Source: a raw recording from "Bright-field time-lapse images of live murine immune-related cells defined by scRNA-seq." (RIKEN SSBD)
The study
The depositors filmed single live mouse cells in bright field, isolated each with an automated cell picker and profiled it by single-cell RNA sequencing, which gave its type. One set covers three cell lines (T cell, leukemia, hematopoietic progenitor), imaged as a mixture (inferred from the file name); another covers primary blood CD4+ T, CD8+ T and B cells.

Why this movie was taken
It is one of many single-cell recordings, collected to pair a live cell's appearance with its sequenced type, and was not chosen for any event. This cell was typed as the hematopoietic progenitor line. Greyscale transmitted light, one focal plane, 20x objective, inverted microscope; brightness is optical contrast and depends on focus, not a reporter. 30 frames, 1 min apart, 0 to 29 min. The field is a 32 x 32 µm crop, enlarged 4x from 100 x 100 px (0.08 µm per pixel as shown), with fixed contrast and no frames dropped or averaged. The crop appears re-centred on the cell in each frame (inferred), so travel across the dish cannot be read. No treatment or stimulus is recorded; medium, temperature and substrate are unknown.

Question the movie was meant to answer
What do the shape, outline and internal texture of this cell look like over 29 minutes, and do they change?

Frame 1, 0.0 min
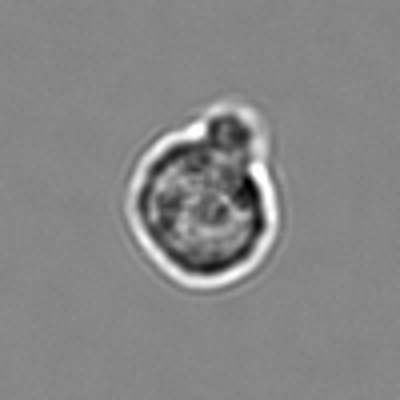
This is a single mouse hematopoietic progenitor-line cell, an immature blood cell that normally grows in suspension or loosely attached. In such cells a large nucleus fills most of the volume, surrounded by a thin layer of cytoplasm with mitochondria and vesicles. Under the membrane lies an actomyosin cortex: its tension rounds the cell up, and where it weakens or detaches, or where actin polymerises locally, the surface pushes out as a bleb, ruffle or uropod-like knob. The recording asks how stable this surface and interior are over half an hour in an unstimulated cell whose identity was later read from its RNA.

At the start the cell is compact and apparently intact, with a body about 10–12 µm across and a sharp, continuous refractile edge around most of it. Rounding like this fits a tensed cortex and little spreading. One pole breaks the symmetry: a knob 3–4 µm wide projects there, with dark, structured contents, so it is probably more than a clear, fluid-filled bleb. It could be a cytoplasm-filled protrusion, a uropod, or an attached fragment or small body; one frame cannot decide. The mottled interior reflects nucleus and organelles together, without a nuclear boundary I can trace confidently. Nothing here establishes division or death.

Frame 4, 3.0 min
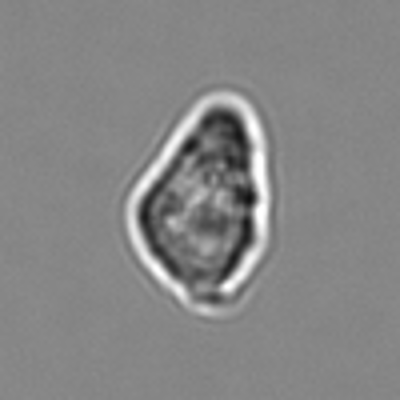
The progenitor cell stretches along one axis and yields at both ends: it turns from a round body with a knob into an elongated, tapered cell. The knob's neck widens by 1 min, and by 2 min it has merged into a smooth cone, so the knob is probably cytoplasm continuous with the body, which argues against the attached fragment I left open. The lengthening comes in the last minute, from roughly 15 to 18 µm overall, as the body narrows and its flanks straighten.

Opposite the cone, the edge first thins at one corner at 2 min, and by 3 min a small, weakly refractile protrusion caps that pole. A bleb or a thin actin-driven lamella would both fit.

Reshaping within minutes suits a cortex whose actomyosin tension is redistributed, squeezing the flanks while the poles yield. The interior texture rearranges too, perhaps as nucleus and organelles are displaced, though focus contributes. This is not yet polarity in the leukocyte sense of a leading edge and a rear uropod, because both ends give way and the front cannot be told without travel. The outline remains intact, with no sign of lysis.

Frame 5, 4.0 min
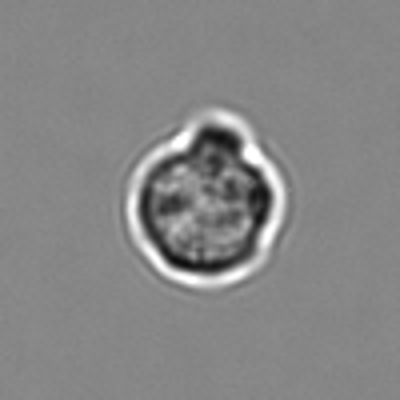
The progenitor cell pulls back into a ball within one minute, so the elongation was a reversible excursion. Overall length falls from about 18 to 15 µm, the body becomes nearly circular at about 12–13 µm, and the weakly refractile cap at the far pole is gone, replaced by a continuous smooth edge. Tension in the actomyosin cortex has probably risen or evened out around the body, drawing the protrusion in; release from a weak attachment could also let the cell recoil.

The cone does not retract completely: a dark-tipped knob 3–4 µm wide remains, with sharp notches at its base. If the cell has not rotated, this is the original pole, suggesting a persistently different patch of cortex with contraction around its neck. The knob's contents still appear continuous with the body. The interior texture has rearranged again, consistent with cytoplasm flowing back, though focus may contribute. A slight flank indentation shows that the rounding is incomplete.

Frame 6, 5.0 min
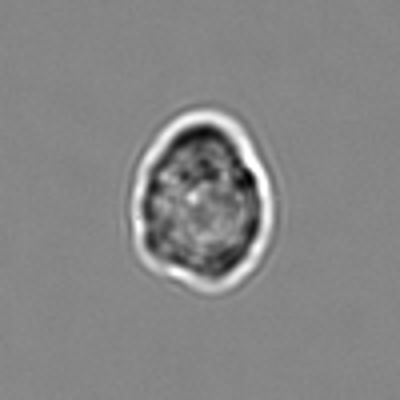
The progenitor cell relaxes the constriction below its knob and takes the knob back into the body. The sharp notches at the base are gone, and a smooth, broad dome now forms the narrower end of an egg-shaped cell. Overall length stays near 14–15 µm while the body narrows from about 12 to 11 µm, so the cell seems to be redistributing its contents rather than clearly swelling or shrinking. The likely cause is loss of a local actomyosin contraction at the neck, letting cytoplasm flow freely between knob and body, with mild squeezing of the flanks.

The neck is therefore transient, which weakens the case for a stable uropod. The knob widened in a similar way before the earlier elongation, but whether another stretch follows is open. At the opposite pole, a shallow dent beside a blunt bulge shows that cortical tension is still uneven. Dark granules, probably organelles, now lie below the dome; the small bright spot could be a vesicle or a focus effect. The outline remains continuous.

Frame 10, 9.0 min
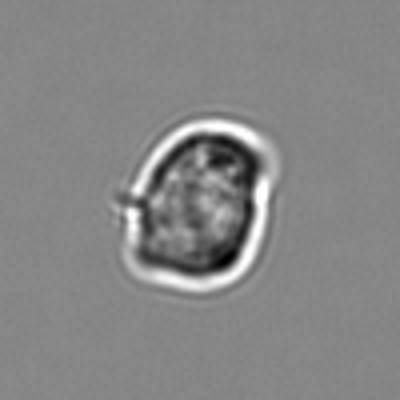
The progenitor cell keeps remodelling its cortex without settling on a lasting axis. The stretch left open at 5 min does not follow: by 6 min the cell rounds up, shortening to about 12–13 µm, then lengthens to only about 14 µm at 7 min with smooth, taut flanks. At 8 min one flank dents inward below a blunt shoulder near the former dome. By 9 min the dent is shallower and a weakly refractile cap covers the shoulder, consistent with local contraction beside yielding cortex that forms a bleb or thin lamella.

On the opposite flank, a dark projection 1–2 µm long interrupts the bright edge at 9 min. It could be a fine actin-based protrusion, a membrane tether or a particle touching the cell; one frame cannot tell. The facing indentations do not form a division furrow.

A pale, dark-rimmed spot under the dome at 6 min, possibly a vacuole, is not recognisable at 7 min, so movement out of focus is as likely as loss. There is no sign of lysis.

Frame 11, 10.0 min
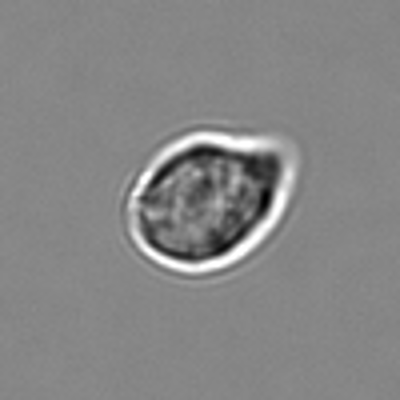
The progenitor cell gathers into a teardrop with one pointed end, probably as its contractile cortex squeezes the body and cytoplasm moves into the yielding corner. The point forms about where the weakly refractile cap sat at 9 min and now has dark, granular contents. If it is the same site, the cap was probably the start of a cytoplasm-filled protrusion, although rotation of the cell could also shift the axis. One side of the point is slightly concave, consistent with local contraction at its base. Overall length stays near 14 µm while the body narrows to about 10 µm, so this is redistribution more than a real stretch.

Elsewhere the dents and blunt shoulder smooth into an even curve. The dark flank projection no longer extends outside; a weakened edge with a dark spot just inside remains near its former site. That favours a retracted protrusion or tether, but a particle that detached or moved out of focus is still possible.

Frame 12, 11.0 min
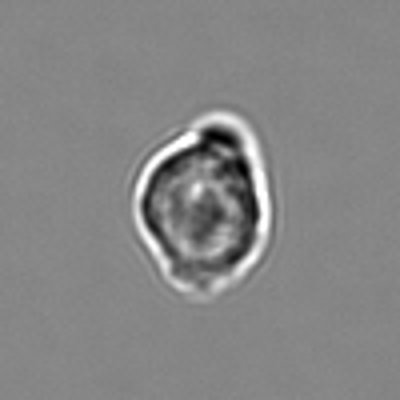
The progenitor cell converts its point into a rounded knob while the opposite pole also gives way, so it is again yielding at both ends, as at 3 min. Overall length is about 15 µm and the body stays near 11 µm wide, suggesting that cytoplasm is pushed poleward without clear swelling. The knob, about 4 µm wide, meets the body at a sharp notch on one side but runs smoothly into the straight flank on the other. Local contraction or a membrane fold at that shoulder would fit, and a pressure-driven bulge is plausible.

At the far pole, the edge thins over a blunt, weakly refractile bulge with a small dark spot, consistent with weaker cortex. Both poles lie in new directions. If they are the former point and weakened edge, the cell has turned while deforming; new protrusions remain possible.

A rounder, pale-rimmed central region about 7 µm across may be the nucleus, though focus may explain its clarity.

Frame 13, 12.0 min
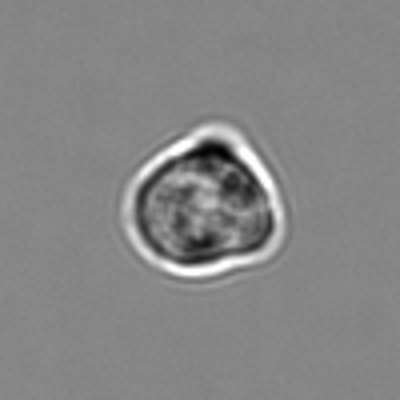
The progenitor cell pulls both poles in and spreads sideways, ending the two-ended stretch within a minute, much as the 3 min excursion was reversed by 4 min. Length falls from about 15 to 12 µm while width grows from 11 to 13 µm, so cytoplasm is probably being pushed back from the poles into the flanks, without clear volume loss.

The knob sinks to a low, dark-tipped apex and its sharp notch opens into a smooth slope, which favours a relaxed local constriction over a lasting fold. At the far pole, a continuous edge replaces the thin, weak one, consistent with the cortex contracting or re-forming there. A new blunt lobe now bulges beside that pole, next to a shallow dent, so tension remains uneven.

Dark granules below the apex stay on the same side, which argues against a large rotation in this minute. The pale-rimmed central region is no longer distinct, so its identity as the nucleus remains unconfirmed.

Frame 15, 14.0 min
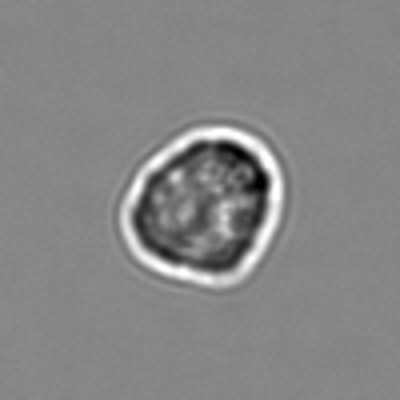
The progenitor cell absorbs its side lobe and then blunts its apex, without another strong stretch. By 13 min the lobe and neighbouring dent have smoothed into an egg about 13–14 µm long and 12 µm wide, so the uneven tension there lasted only about a minute. By 14 min the narrow apex has become a wide dome, but the cell keeps the same proportions, about 14 by 12 µm. Its long axis has swung by roughly 50°, and the interior pattern is best matched by a turn of about 40–70° the same way, so the cell has probably rotated while its apex relaxed. Its sides are straighter, with a blunt corner opposite the dome, suggesting that cortical tension still varies around the circumference.

Dark, granular cytoplasm stays near the dome and lies towards one flank by 14 min, as that turn would predict, though internal flow may add to it. Small pale-and-dark rings about 1 µm across there could be vesicles, though focus can produce similar rings. This recurring association suggests that organelles gather beside the protruding cortex, perhaps because the nucleus occupies the other side, but no nuclear boundary confirms it. The edge remains continuous.

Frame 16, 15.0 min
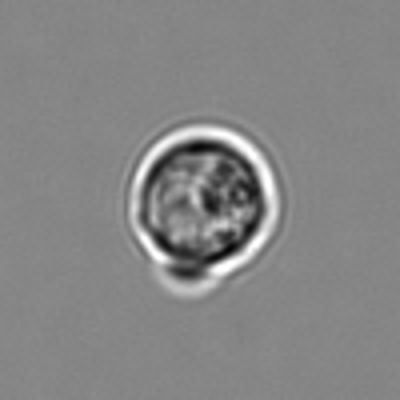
The progenitor cell rounds up and pushes out a small, smooth bulge through one narrow stretch of its surface, most likely a bleb. As the dome and straight sides become an almost circular body about 12 µm across, down from roughly 13 µm, a weakly refractile cap about 4–5 µm wide and 2 µm high appears. The body's bright edge breaks off sharply on both sides of it. Simultaneous rounding and bulging suggest that the contracting cortex raises internal pressure and cytoplasm escapes where the membrane has detached or the cortex has failed. A thin actin-driven lamella, or part of the cell lying in another focal plane, remains possible.

If the cell has not turned, the bulge arises from the flattened side rather than the old dome. Dark granules and a ring-like, possible vesicle stay on the flank away from it, weakening my suggestion that organelles gather beside protruding cortex. The smoother opposite half could hold the nucleus, but shows no definite boundary.

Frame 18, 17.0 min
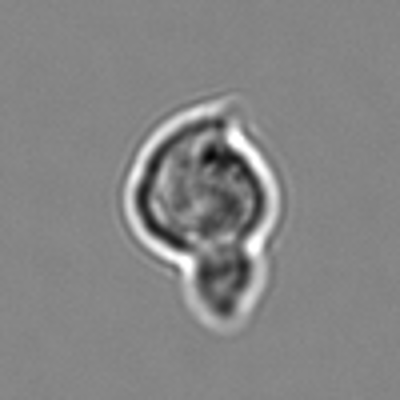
The progenitor cell drives cytoplasm out through the site of the 15 min cap, building its longest extension so far. By 16 min the cap has broadened into a cone on a teardrop about 15 µm long. By 17 min this is a dark, granular protrusion about 6 µm long, with sharp notches at its base, and overall length reaches about 19 µm. The cap was therefore probably the start of a cytoplasm-filled protrusion, not just a clear bleb. Contraction around the neck plus pressure from the body would explain the shape. The body stays about 12 µm wide, so tilting of a protrusion into view may add some length.

A pale arc at 16 min separates the cone from a rounded region 8–9 µm across, which largely stays behind the neck at 17 min. This could be the nucleus, too bulky to follow the cytoplasm, and would fill more of the body than I suggested at 15 min.

At the opposite pole, the edge breaks at a small, weakly refractile point beside dark granules, so the cell again yields at both ends. It resembles the 3 min stretch; the unequal lobes alone do not indicate division.

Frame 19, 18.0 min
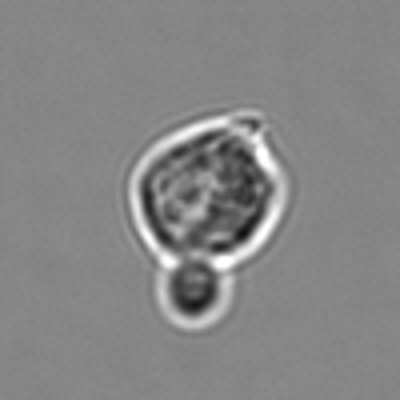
The progenitor cell tightens the neck of its protrusion and the protrusion rounds into a ball, ending the outward push. The neck narrows from about 4 to 3 µm, and the tapered protrusion becomes a smooth knob with a dark core about 4 µm across. The knob is not drawn in: its tip still lies about 11 µm from the body's centre and the cell still spans about 18 µm. This fits an actomyosin ring closing the base while tension rounds the membrane beyond it. The knob's coarse granules give way to a more even interior, perhaps because organelles returned to the body, though focus could hide them.

A pale band crosses the neck, but it cannot show whether cytoplasm still connects the two parts; recoil and pinching-off both remain possible.

At the opposite pole, the weak point becomes a small hooked flap about 2 µm long, probably a lamella or bleb, beside a flattened flank. The dark granule cluster there disperses into a mottled body, and the rounded region is no longer distinct, so its identity as the nucleus stays unconfirmed.

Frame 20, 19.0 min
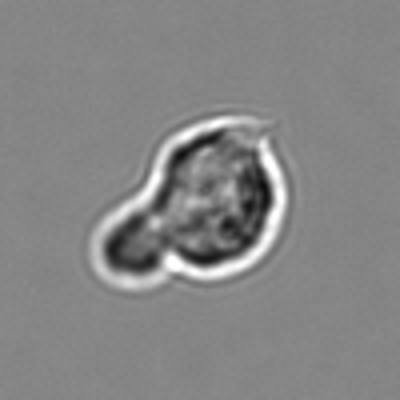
The progenitor cell partly relaxes the neck on one side, and its ball-like knob becomes a broader lobe blending back into the body. One notch opens into a long, smooth concave flank while the other stays sharp, so contraction now looks asymmetric rather than a uniformly closing ring. Grey interior runs across the widened neck with only a small bright spot at one edge. This favours continuous cytoplasm and weakens the pinching-off option from 18 min, though one focal plane cannot prove it.

Overall length stays near 18 µm, so the lobe has not been drawn in. It has swung roughly 50° around, and the body's interior pattern is best matched by a turn of 50–60° in the same sense. The whole cell has therefore probably rotated and carried the lobe with it, which fits a lobe anchored to one patch of cortex. The flap, however, keeps its direction in the field and thins into a fine, open-edged tip. On a turning cell it must have slid along the surface or been replaced by a new flap. Dark granules now lie mainly along the flank away from the lobe.

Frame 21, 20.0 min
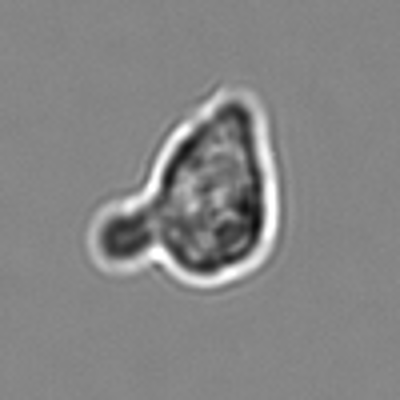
The progenitor cell now drives cytoplasm into the pole that carried the thin flap, while its older lobe shrinks. The open-edged tip has become a blunt, tapered cone with dark contents and an almost closed outline, and the body lengthens from about 13 to 16 µm as its flanks straighten. The flap was therefore probably the start of a cytoplasm-filled protrusion, like the cap at 15 min: weak cortex yields first, then pressure from the contracting flanks fills it.

The lobe's interior shrinks from about 4.5 to 3.5 µm across, and a notch returns on the side of the neck that had relaxed, consistent with renewed contraction returning some cytoplasm to the body. A pale band crosses the neck, but grey material still spans it, so pinching-off is not shown. A dark, pale-rimmed spot, possibly a vesicle or organelle cluster, stays near the flank away from the lobe, arguing against much rotation this minute. The lobe now sits on the flank of the new long axis, so the cell has competing protrusions rather than one stable front.

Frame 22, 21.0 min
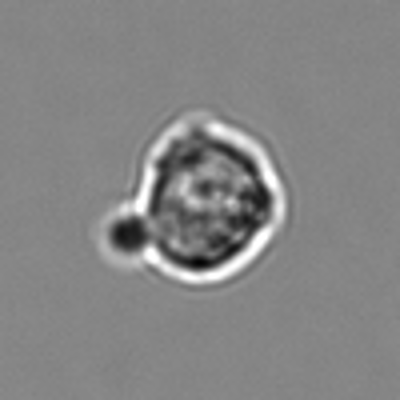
The progenitor cell pulls its new cone back into the body and rounds up, so the outflow that began at 20 min lasted about a minute. The body shortens from about 16 to 14 µm and broadens to nearly 12 µm, as at 4 and 12 min. Probably its cortical tension has risen or evened out, pushing cytoplasm back into the flanks. Recovery is incomplete: near the former cone, a weakly refractile cap about 3 µm wide interrupts the edge, and a blunt corner bulges beside dark granules on the flank opposite the lobe. The granules stay on that flank, arguing against a large rotation.

The older lobe shrinks to a compact ball with a dark core about 3 µm across, consistent with further drainage through its constricted base. A tilt or focus shift could also make it darker and more uniform. The body's dark rim stays open at the neck, with grey material there, so continuity remains likely, but pinching-off is not excluded.

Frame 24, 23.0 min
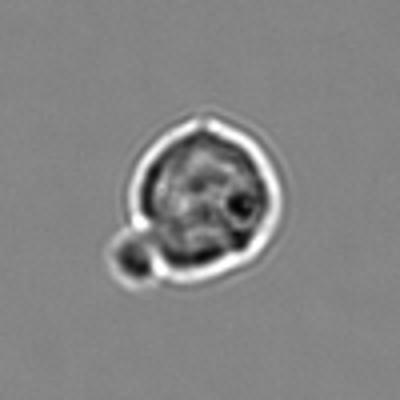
The progenitor cell runs through another push and recoil, while its old lobe briefly reopens to the body. At 22 min the weak cap near the former cone becomes a smooth taper with a complete edge, and the body lengthens from about 14 to 15 µm. At the same time the lobe's neck widens and grey, granular material runs unbroken through it. Relaxed contraction at the base would let cytoplasm back in, and this makes the pinching-off left open at 21 min unlikely.

By 23 min the body rounds to about 13 by 12 µm, leaving a blunt corner with a narrow break in its edge. The neck tightens unevenly: one notch cuts in deeply, while grey material still bridges the other side, and the lobe becomes a compact knob.

The lobe swings about 20° between 22 and 23 min, and the body's interior turns 15–20° in the same sense, so the cell has probably rotated slightly and carried the lobe along. Dark granules remain on the flank away from the lobe. They gather into a spot about 2 µm wide with a pale rim, possibly a vesicle or organelle cluster, though focus may sharpen it. A shallow dent forms nearby.

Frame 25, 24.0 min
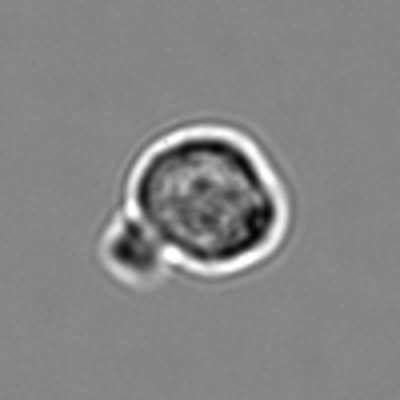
The progenitor cell closes its blunt corner and lets its old lobe expand again, another switch in where its surface yields. The body stays about 13 by 12 µm, but its longer axis now runs across the former one. The corner and its edge break have rounded into a continuous border, and the shallow dent has smoothed, so cortical tension there has probably evened out.

The deep notch beside the lobe retreats, widening its base from about 4 to 5 µm. The lobe broadens and its compact dark core becomes uneven, consistent with relaxed contraction letting cytoplasm in. However, a dark body margin now runs most of the way across the base. It could be re-forming cortex, or the lobe overlapping the body in another focal plane, so the connection is less clear than at 22 min.

The dark granules shift about 1.5 µm to the flank edge, beneath a new blunt bulge, and lose their pale rim. Two central dark spots nearly hold their places; they might be nucleoli or organelles.

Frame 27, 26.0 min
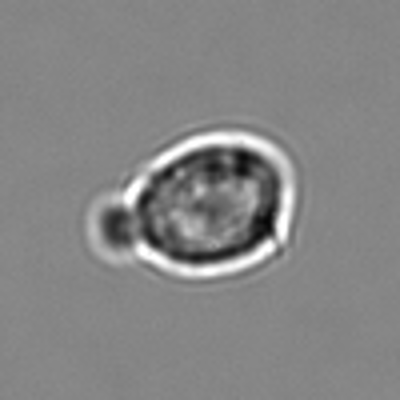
The progenitor cell reopens its lobe to the body and then constricts it again, repeating the neck cycle seen from 22 to 23 min. At 25 min one notch smooths into a nearly straight flank and dark, granular material crosses the neck, so the margin across the base at 24 min was not a lasting seal. By 26 min both notches return, a dark margin again spans the base, and the lobe's core shrinks from about 4 to 3 µm, consistent with renewed contraction returning cytoplasm to the body. Pinching-off is still not shown.

The body briefly forms a blunt corner, then becomes an oval about 14 by 11 µm. A pale arc beneath that corner at 25 min may trace the nucleus, with cytoplasm filling the pocket outside it, but it is gone a minute later.

Opposite the lobe, the edge breaks at a sharp point beside the persistent granules, perhaps weakened cortex or a small protrusion. A second patch of dark granules appears along the flank near the former corner. Between 25 and 26 min the lobe shifts by only about 12°, and the older granules drift about as little in the same sense. A slight turn of the cell is as likely as bending of the lobe, because the rest of the interior changes too much to be followed.

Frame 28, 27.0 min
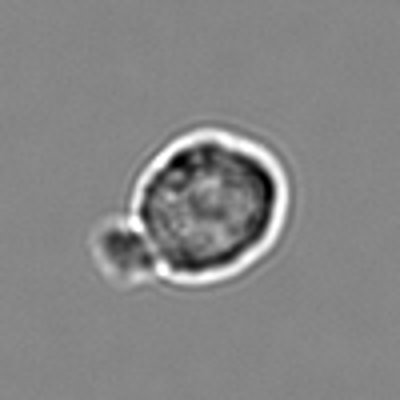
The progenitor cell rounds up again and seals its weak corner while the lobe stays out, continuing the alternation of push and recoil. The body goes from about 14 by 11 µm to a nearly circular 12.5 µm, and a continuous border replaces the sharp edge break opposite the lobe, consistent with cortical tension evening out there. Only a low bump beside a shallow dent remains, on the flank that carries the second patch of dark granules.

The lobe's dark core spreads from about 3 to 4 µm across and looks uneven and fainter, but the lobe's outline does not grow. Its contents may have rearranged, or it may have tilted out of focus; refilling is not shown. A thin pale line now crosses the base where the dark margin was, more distinct than the pale band at 18 min. It could be membrane folded at the neck or an optical edge, so continuity is unresolved at this moment.

The lobe swings back by roughly 15°, undoing its shift of the previous minute, and the patch of granules appears displaced the same way by about 30°. Partial rotation plus internal flow would fit, although the interior match is ambiguous.

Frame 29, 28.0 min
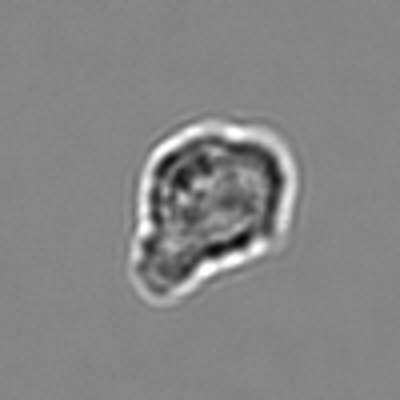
The progenitor cell reopens its lobe to the body, so the pale line across the base at 27 min was not a lasting seal. Grey, granular cytoplasm now runs through a neck widened from about 4 to 6 µm, and the lobe becomes a broad, blunt taper. Relaxation is one-sided: one notch nearly holds its place, while the other opens and retreats about 3 µm along the adjoining flank.

That flank flattens and turns slightly concave, ending in a new corner with a weakened edge. Local contraction there probably squeezes cytoplasm towards the lobe and corner. Overall length changes little, at about 17 µm, so this is mainly redistribution.

The lobe swings nearly 30°, and the granules and interior pattern turn about 25° in the same sense, so the cell has probably rotated with its lobe while one flank reshaped. The low bump stays at the same direction in the field, so it has probably shifted along the turning surface or re-formed. A smoother, rounded region beside the granules could be the nucleus, though its boundary remains incomplete.

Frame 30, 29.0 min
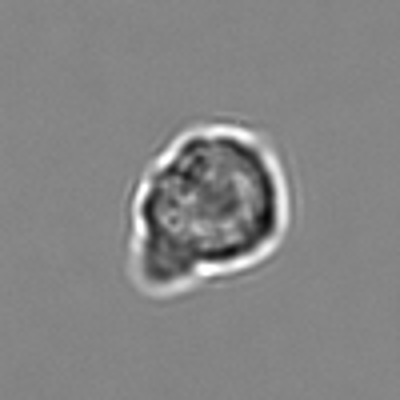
The progenitor cell rounds its body again and draws its lobe partly back, so the squeeze of the previous minute lasted no longer than earlier ones. The flank that was concave at 28 min now bulges outward and its weak corner closes into a continuous edge, while overall length falls from about 17 to 16 µm. Local contraction there has probably relaxed, letting cytoplasm return from the shortened lobe. The neck narrows slightly to about 4–5 µm, with one sharp notch, but grey material still runs through it. The lobe's paler, broader border could mean thin, weak cortex or a focus change.

Tension now seems to shift to the granule-bearing flank, where a new dent forms over the loosened dark granules. A ring about 1–1.5 µm wide appears near the lobe, perhaps a vesicle.

Over 29 minutes, shape and texture change by the minute, yet the cell keeps one lobe from about 17 min onward. There is no visible division or lysis, and the nucleus remains unconfirmed.

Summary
This hematopoietic progenitor-line cell stays intact but remodels its surface almost every minute. Its shape probably reflects a balance between actomyosin cortical tension, internal pressure and local weakness of the cortex: where the surface yields, cytoplasm pushes out, and when tension evens out, the cell rounds again. Neither actin nor myosin was labelled, so this mechanism is inferred.

The cell starts with a knob at one pole (0 min), stretches to about 18 µm (3 min) and recoils (4 min). Until 14 min it alternates between eggs, teardrops (10 min), a two-ended stretch (11 min) and rounder forms, without a lasting axis. A weakly refractile cap at 15 min becomes a granular protrusion by 17 min, and the cell spans 18–19 µm from 17 to 20 min. From then on one lobe persists, although its neck repeatedly narrows (18, 23, 26–27 min) and reopens (19, 22, 25, 28 min). The cell probably also turns, by about 50–60° (18–19 min), 15–20° (22–23 min) and 25° (27–28 min), carrying the lobe with it. At 29 min the lobe is partly drawn in. No division, lysis or pinching-off is visible.

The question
The movie answers clearly for shape and outline and partly for texture. The body is usually 11–13 µm across and the outline ranges from nearly round to teardrop (10 min) to body plus lobe (17, 23, 29 min); the body itself is nearly round at 4 and 27 min. A refractile edge surrounds most of the cell, with brief thin or broken stretches (3, 17, 23 min). The interior is mottled, with dark granules and occasional rings. All three features change within a minute, but the cell shows no clear trend in size. Texture changes are less certain because one focal plane mixes organelle movement, rotation and focus. The nucleus is never confirmed, and one cell cannot define its type: of two other cells of this line in the dataset, one repeatedly forms similar knobs and caps, while the other stays rounder, and neither elongates as much.

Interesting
1. Thin caps precede filled protrusions (15–17 and 19–20 min). Cortex may yield first, then pressure drives cytoplasm in; in zebrafish germ cells, blebs fill by cytoplasmic inflow without a change in cell volume (PMC6391022). The sequence is fairly clear, but the mechanism is uncertain, and not every cap leads to outflow. Film membrane and F-actin reporters at seconds-scale intervals, with myosin or Arp2/3 inhibition, to separate blebs from lamellae.

2. One lobe outlasts repeated neck constrictions from 17 min and seems to turn with the cell. Blebs usually retract over 1–2 min (PMC4632591), so a lobe lasting more than 10 min is not a typical single bleb. It could be a uropod-like domain or a persistently weak patch of cortex. I am confident that it persists, moderately confident that it stays connected, and unsure of its identity. In migrating leukocytes, CD44 and ezrin-family proteins mark the uropod (PMC2794375), so image these with myosin in 3D, and bleach a cytoplasmic dye in the lobe to test exchange.

3. A rounded region stays behind the neck while granular cytoplasm enters the protrusion (16–17 min). The nucleus may be too bulky to follow; confidence is low. A live DNA dye with z-stacks would test this, and a viability dye and annexin V would check whether the blebbing reflects stress or early apoptosis.

